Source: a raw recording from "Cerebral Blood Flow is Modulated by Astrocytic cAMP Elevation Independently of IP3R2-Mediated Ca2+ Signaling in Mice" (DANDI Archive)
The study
The authors ask whether raising cAMP in mouse cortical astrocytes changes blood vessel diameter, and whether this needs calcium release through IP3R2. bPAC, a bacterial enzyme that makes cAMP under blue light, is expressed in astrocytes by AAV. Control mice, IP3R2 knockouts, startle and whisker stimulation serve as comparisons.

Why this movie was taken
It is one of several recordings of bPAC and control mice given a 25 ms blue-light pulse; it was not chosen for what it shows and may be uneventful. Male C57BL/6j bPAC mouse, about 10 weeks, ketamine-xylazine anaesthesia; somatosensory cortex from above, one-photon macroscope. Albumin-mScarlet labels plasma, so surface vessels are bright; astrocytes, cAMP and calcium are not shown. Left: fluorescence. Right: smoothed change from the first 18 s (grey none, white brighter, black dimmer, ±5%). Bright lines along both walls mean widening, dark lines narrowing; one of each means movement. Even brightening can come from background bleaching. Clip 0 to 119.2 s, 150 frames, 0.8 s apart, each averaging 4 raw frames; an excerpt, downsized, with sideways shifts corrected and broad brightness changes divided out. The pulse is expected at about 19 s but is not stored in the file. Scale not recorded.

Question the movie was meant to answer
Does the diameter of the surface vessels change after the light pulse, and if so where, when and in which direction?

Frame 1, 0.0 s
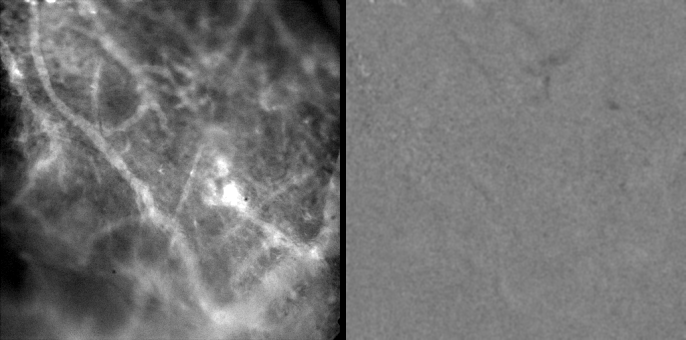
The mouse's cortical surface is at rest, its pial vessels carrying albumin-mScarlet-labelled plasma about 19 s before the expected light pulse. A long trunk crosses the field, giving off or collecting thinner branches, with a finer network between them. Without flow direction, I can't firmly tell arteries from veins.

Smooth muscle in the arterial walls normally sets diameter, balancing constricting tone against relaxing signals, while veins follow more passively. Astrocytes, unseen here, contact these vessels from below through the glia limitans and wrap penetrating arterioles with their endfeet. Light-activated bPAC should raise cAMP inside astrocytes only, so any response in the muscle would have to be relayed, perhaps by potassium, metabolites or prostaglandins. The comparison with IP3R2 knockouts tests whether that relay needs astrocyte calcium release; this single movie cannot.

The larger vessels now sit close to their own 18 s average, since the change map is nearly flat and no trunk has clear paired wall lines. Some fine branches in the upper network, and one small spot beside them, are slightly dimmer than that average, so they probably hold a little less plasma at this moment. That fits spontaneous vasomotion, though a slight focus shift could look the same.

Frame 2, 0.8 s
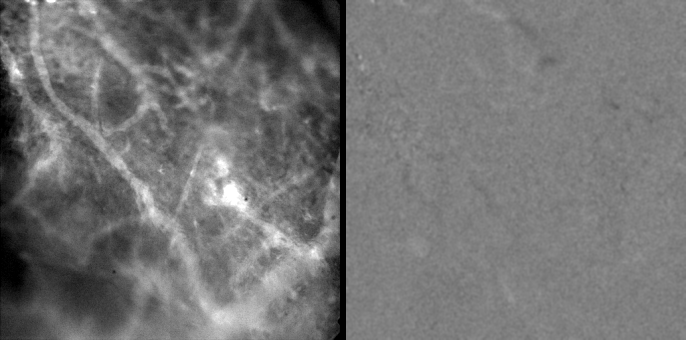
The cortical vessels are still at resting diameter: no trunk has gained paired wall lines, and the pulse is still about 18 s away.

In the upper fine network, the thin dim branch of the first frame has returned to its average within 0.8 s, and only a weaker dim patch remains at its junction. A faint brighter streak beside a darker one now lies along a vessel just above it. That speed weakens my earlier vasomotion reading, because spontaneous arterial oscillations in mouse cortex usually run near 0.1 Hz, so a muscle-driven change would be expected to last several seconds. More likely, breathing or the heartbeat slightly shifted or defocused the tissue, or red cells, which exclude the labelled plasma, briefly clustered in these narrow branches. Either way, this flicker sets the background that a response to the pulse must exceed, in size and in duration.

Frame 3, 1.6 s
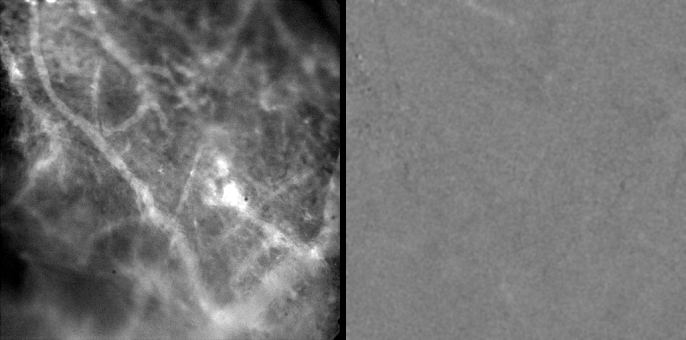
The pial vessels are still holding their resting diameter, with the expected pulse more than 17 s away. The trunk and its larger branches show no paired wall lines, so arterial muscle tone is not visibly changing at this resolution.

In the upper fine network, the dim junction has returned almost to its average, and so has the darker streak above it. Each deviation has therefore lasted only about a second, which again suggests passing red-cell clusters or slight tissue motion rather than a cycle of muscle contraction. The faint brighter streak near the upper edge remains without its dark neighbour. A simple sideways shift would normally keep both, so a little extra plasma in a narrow vessel, or a small focus change, now seems somewhat likelier there. It is a single weak line, too little to call widening.

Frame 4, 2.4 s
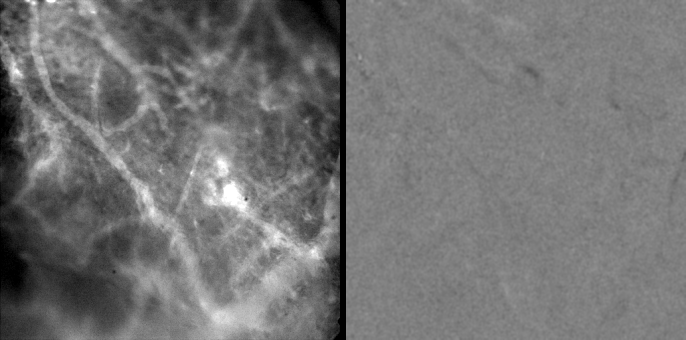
The cortical vessels are still at resting tone, and most of the flicker lies in connected thin branches of the upper network. A short segment there has dimmed by about half a percent, and a small branch continuing from it has dimmed more weakly, while the trunk stays close to its average. A small spot on a branch farther along is also dim, but it has been so since the first frame. The vessel at the field's border is dimming along its inner wall; its outer wall lies at or beyond the border, so the missing partner line cannot separate narrowing from movement.

These dim places do not share one time course: the spot began earlier and the border vessel is changing more gradually. That argues against a single tissue shift and fits varying red-cell content in individual branches at least as well. Each frame averages about 0.8 s, which should blur most breathing and heartbeat motion but could leave some residue. The bright streak near the upper edge has largely faded.

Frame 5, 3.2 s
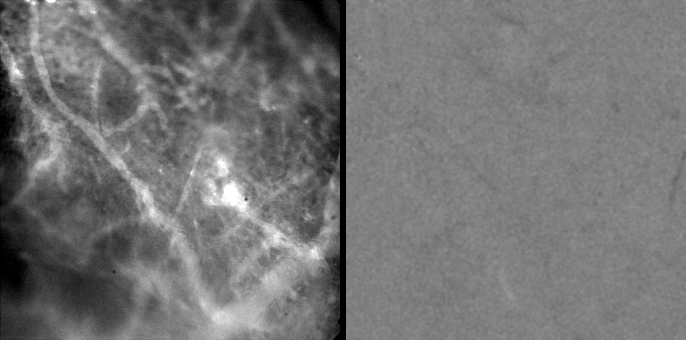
The cortical vessels are still at resting tone about 16 s before the expected pulse, and most of the flicker has again changed place. The dim segment in the upper fine network has gone, the spot farther along persists weakly, and faint dark traces now follow a branch nearby and part of the trunk. The trunk's trace is a single weak line with no partner, so it does not show narrowing.

The vessel at the field's border differs: its inner wall has stayed dim for two frames, longer than the segment's dimming. A slight tissue shift is possible, but the neighbouring branches show no matching displacement. A slow change in that vessel's own plasma content, or slow vasomotion, could begin the same way.

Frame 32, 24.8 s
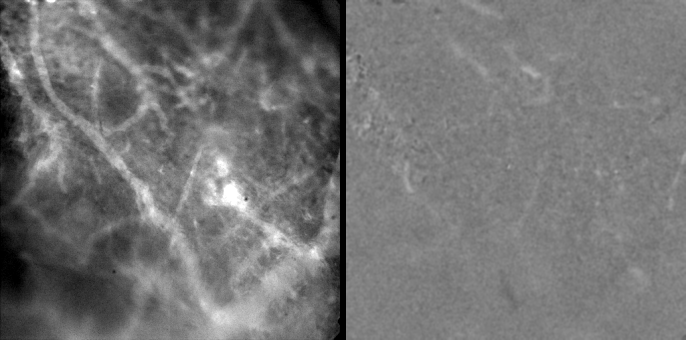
About 6 s after the expected pulse, one pathway in the upper network has carried extra plasma signal for about 4 s, while the trunk keeps its diameter. Before the pulse its short segment alternated between bright and dim every 3-4 s, by roughly half a percent, and a parallel vessel beyond it tended to dim as it brightened. The segment was dim at about 18-19 s, then rose, and since 20.8 s it has stayed about 0.6-1.1% bright, longer than any earlier bright phase.

The brightening fills the segment and runs along its continuation into one side of a broader vessel, which has not widened. The same pattern appeared for about a second near 14 s, before the pulse. Red cells exclude the labelled plasma, so an uneven sharing of red cells between branches fits best. Breathing motion sampled too slowly, or slight dilation of the segment, remains possible, and one event cannot be tied to cAMP.

The border vessel and a branch beside the lower trunk have each brightened and dimmed over several seconds, beginning before the pulse, so those swings are spontaneous. Fine mottling has started beside the trunk, where tissue has drifted slightly.

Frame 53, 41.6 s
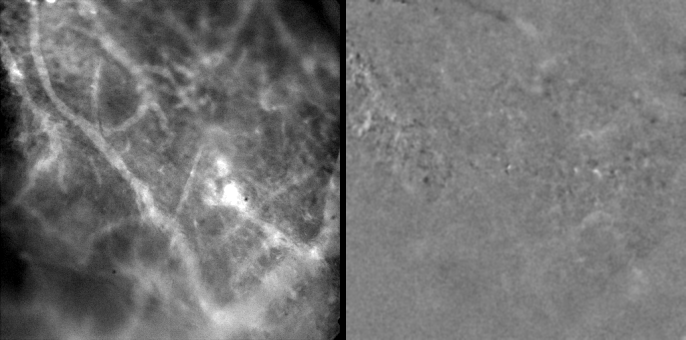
About 22 s after the expected pulse, the trunk has still not changed diameter by more than the few percent seen at rest, so its muscle has not visibly relaxed or contracted. In oocytes bPAC's activity decays with a time constant of about 10 s (PMC8522238), so little of the enzyme may still be active, though astrocyte cAMP could outlast it.

The upper-network segment's bright period ended at about 28 s. After a brief rebrightening it swung below baseline at 31 s, and it has since alternated again, less regularly, with another dim phase at about 40-41 s. A neighbouring short branch brightened separately for about 3 s from 33.6 s. This return to swings above and below baseline fits changing plasma and red-cell content better than a dilation slowly fading, though brief dilation is not excluded. The border vessel faded below baseline from about 31 to 38 s, then recovered, so it too is fluctuating.

The larger vessels have begun to look slightly brighter than the tissue beside them. Fine mottling also persists, stronger beside the trunk and extending across mid-cortex. It stays in the same places and follows no vessel walls, so probably fixed structures are drifting or bleaching.

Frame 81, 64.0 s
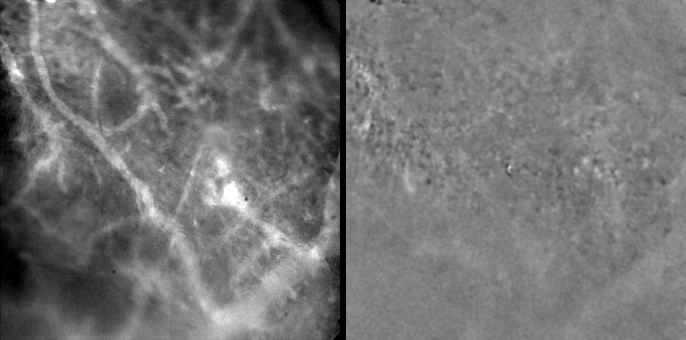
About 45 s after the expected pulse, the trunk and its larger branches are still near resting diameter, but they are slowly becoming brighter than the tissue beside them, by about a quarter to half a percent. Both edges of the trunk hold their spacing. Less fluorescence from bleaching background would make filled vessels stand out this way, and a higher plasma fraction is another possibility. bPAC's own activity has probably mostly decayed by now, though cAMP and slower signals relayed from astrocytes could outlast it.

The upper-network segment keeps alternating irregularly, with a bright phase of about 2 s near 59-61 s, so longer bright phases can occur without a new pulse. The border vessel brightened to a peak near 62 s and then partly faded, fluctuating on top of a slow rise.

Between the vessels the mottling has strengthened in the same places, and one tiny structure keeps a fixed bright-dark pair, so slow tissue or focus drift probably contributes. A mid-cortical patch has dimmed gradually over roughly 20 s, which fits drift or uneven bleaching better than a passing loss of plasma.

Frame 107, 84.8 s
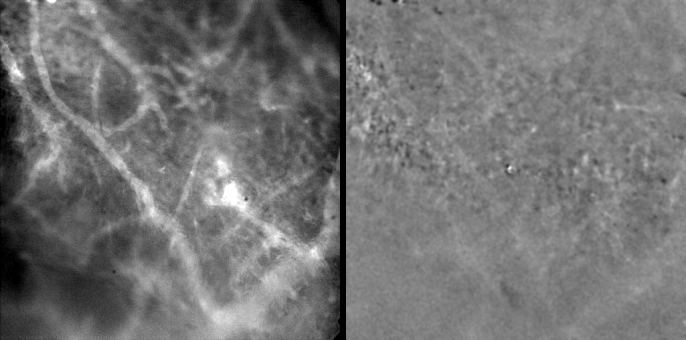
About 66 s after the expected pulse, the trunk's diameter is unchanged, so its smooth muscle is holding the same tone within what this movie can resolve. The new event is local: one fine vessel continuing from the hooked branch began to gain plasma signal at about 76 s and has stayed about 0.6-0.7% bright since 81 s. Its streak is brightest at the end nearest the hook, where the hook itself flashed at about 80 s.

A slow change along one narrow branch probably reflects its red-cell content, since a segment with fewer red cells holds more labelled plasma. In mouse cortex, capillaries do stall, mostly for less than 8 s (PMC10495839), so a stall or rerouted flow is possible here. Slight dilation is too, but the walls are too close to separate, and the delay gives no firm link to cAMP.

Meanwhile the upper-network pathway has become more regular. Its segment brightened at about 68, 72, 76, 79 and 83 s, with dim phases between, and the latest peak spread to several connected vessels. This repeated swing is a rhythm in blood content or breathing motion, not a single shift of the tissue. The fixed mottling persists.

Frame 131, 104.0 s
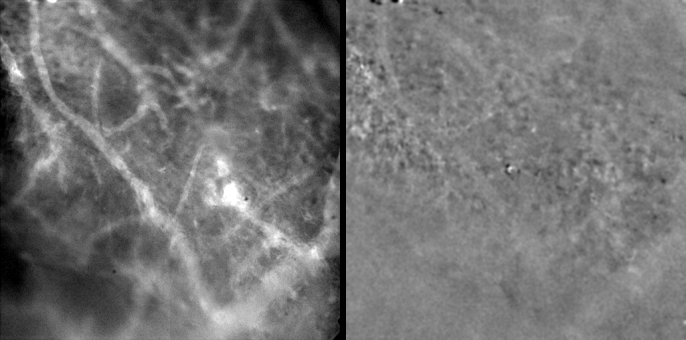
About 85 s after the expected pulse, the trunk still shows no lasting change of diameter. It became brighter for about 5 s, from 98 to 103 s, and its centre has stayed brighter than the neighbouring tissue since, continuing a slow rise. The upper trunk's apparent width peaked 4-5% above rest near 102 s and was back by about 104 s. The middle and lower trunk showed no such peak, and the vessel's edges sat slightly to one side, so movement or a passing plasma change fits better than relaxing muscle.

The fine vessel beyond the hooked branch lost about half its extra plasma signal by 91 s, gained it again to a second peak near 98 s, then lost most of it within about 2 s. A rise that recurs and ends this abruptly fits fluctuating red-cell content, though brief dilation is not excluded.

The oblique branch linking the trunk to the upper network keeps a thin, beaded bright line that has built up slowly rather than appearing now. It has no clear partner along the other wall, so a small shift is as likely as widening. The upper segment's 3-4 s alternation and the fixed mottling continue, and nothing here can be tied to astrocyte cAMP.

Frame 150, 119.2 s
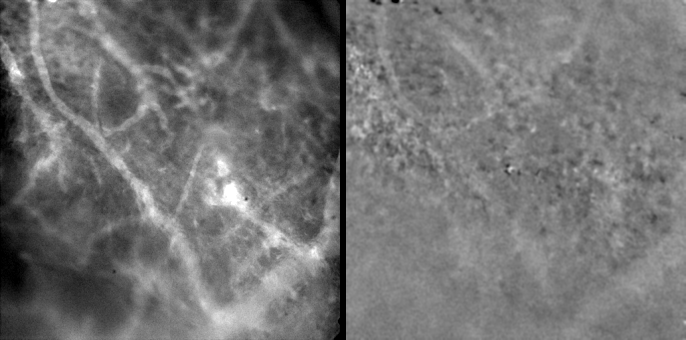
About 100 s after the expected pulse, the larger pial vessels are brighter relative to the tissue around them than at the start, by about 0.4-0.7% along the trunk, yet they show no clear widening. The trunk, the broad vessel feeding or draining the upper network, and a branch near its far side brighten as filled bands. The trunk's edges remain within about 2% of their resting spacing, inside the pre-pulse scatter. The oblique branch's line also persists, and the upper segment has gone on alternating every 3-4 s until the last few seconds.

Relaxing muscle should add plasma most clearly at both walls, although a vessel deepening under one-photon imaging can also brighten through its centre. Because separate vessels brighten evenly together and gradually, bleaching of background tissue is the simplest reading, with slow focus drift or a higher plasma fraction still possible. Over the whole clip, therefore, I find no lasting diameter change that can be tied to the pulse; one of a percent or two could be missed.

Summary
Smooth muscle sets the diameter of cortical surface arteries, and any cAMP signal raised in astrocytes by bPAC would have to be relayed to it. Here only albumin-mScarlet in plasma is visible. The trunk keeps its diameter within about 2% in every averaged period, inside its pre-pulse scatter. The liveliest change is in blood content: one upper-network pathway alternates bright and dim every 3-4 s, before and after the pulse, while a parallel vessel tends to do the opposite. From about 20.8 to 27 s, starting about 2 s after the expected pulse, its segment stayed bright; it swung below baseline at 31 s and the alternation resumed, irregularly at first and regularly after 68 s. One fine vessel gained plasma signal from about 76 s, peaked at 81-86 s and again near 98 s, then lost most of it. The larger vessels became 0.4-0.7% brighter than nearby tissue, gradually from about 30 s onward. Fixed mottling grew steadily, probably from drift and bleaching.

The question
For the large vessels the answer is no, to within a few percent: there is no lasting widening or narrowing of the trunk or the broad upper vessel. Their slow, filled brightening is not evidence of dilation, because the large vessels of a control mouse given the same pulse brighten the same way, by about 1%. A brief response in thinner vessels remains possible. The upper segment's bright period is its longest and begins soon after the expected pulse. However, it repeats a pattern already present at about 14 s, the broad vessel continuing from it did not widen, the segment's walls cannot be separated, and the pulse time is not stored. Changed plasma content explains it at least as well as widening, so a cAMP effect is unproven.

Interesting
1. The 3-4 s alternation is faster than vasomotion, which centres near 0.1 Hz (PMC10942987). It fills connected vessels and reverses in a neighbour, which suggests red cells being shared unevenly between branches. Breathing made to look slow by sampling could also produce it. A control mouse shows a similar rhythm of about 4 s, so it does not need bPAC. Faster imaging with a breathing record would separate these.

2. The alternation gave way to a bright period at about 20.8-27 s. It could be an uneven spell of blood flow, a change in breathing or brief dilation. The two controls and three other bPAC mice show no comparably unusual step at that time, but this is one event. Repeated pulses with logged timing, in bPAC and control mice, with two-photon diameter measurements, would test it.

3. One fine vessel near the hooked branch held extra plasma signal for about 20 s, in two peaks, without similar slow brightening in most neighbours. Fewer red cells, from a stall or rerouted flow, is my tentative reading; slight dilation or focus change is possible. Line scans with labelled red cells would measure their flux and the vessel's diameter together.

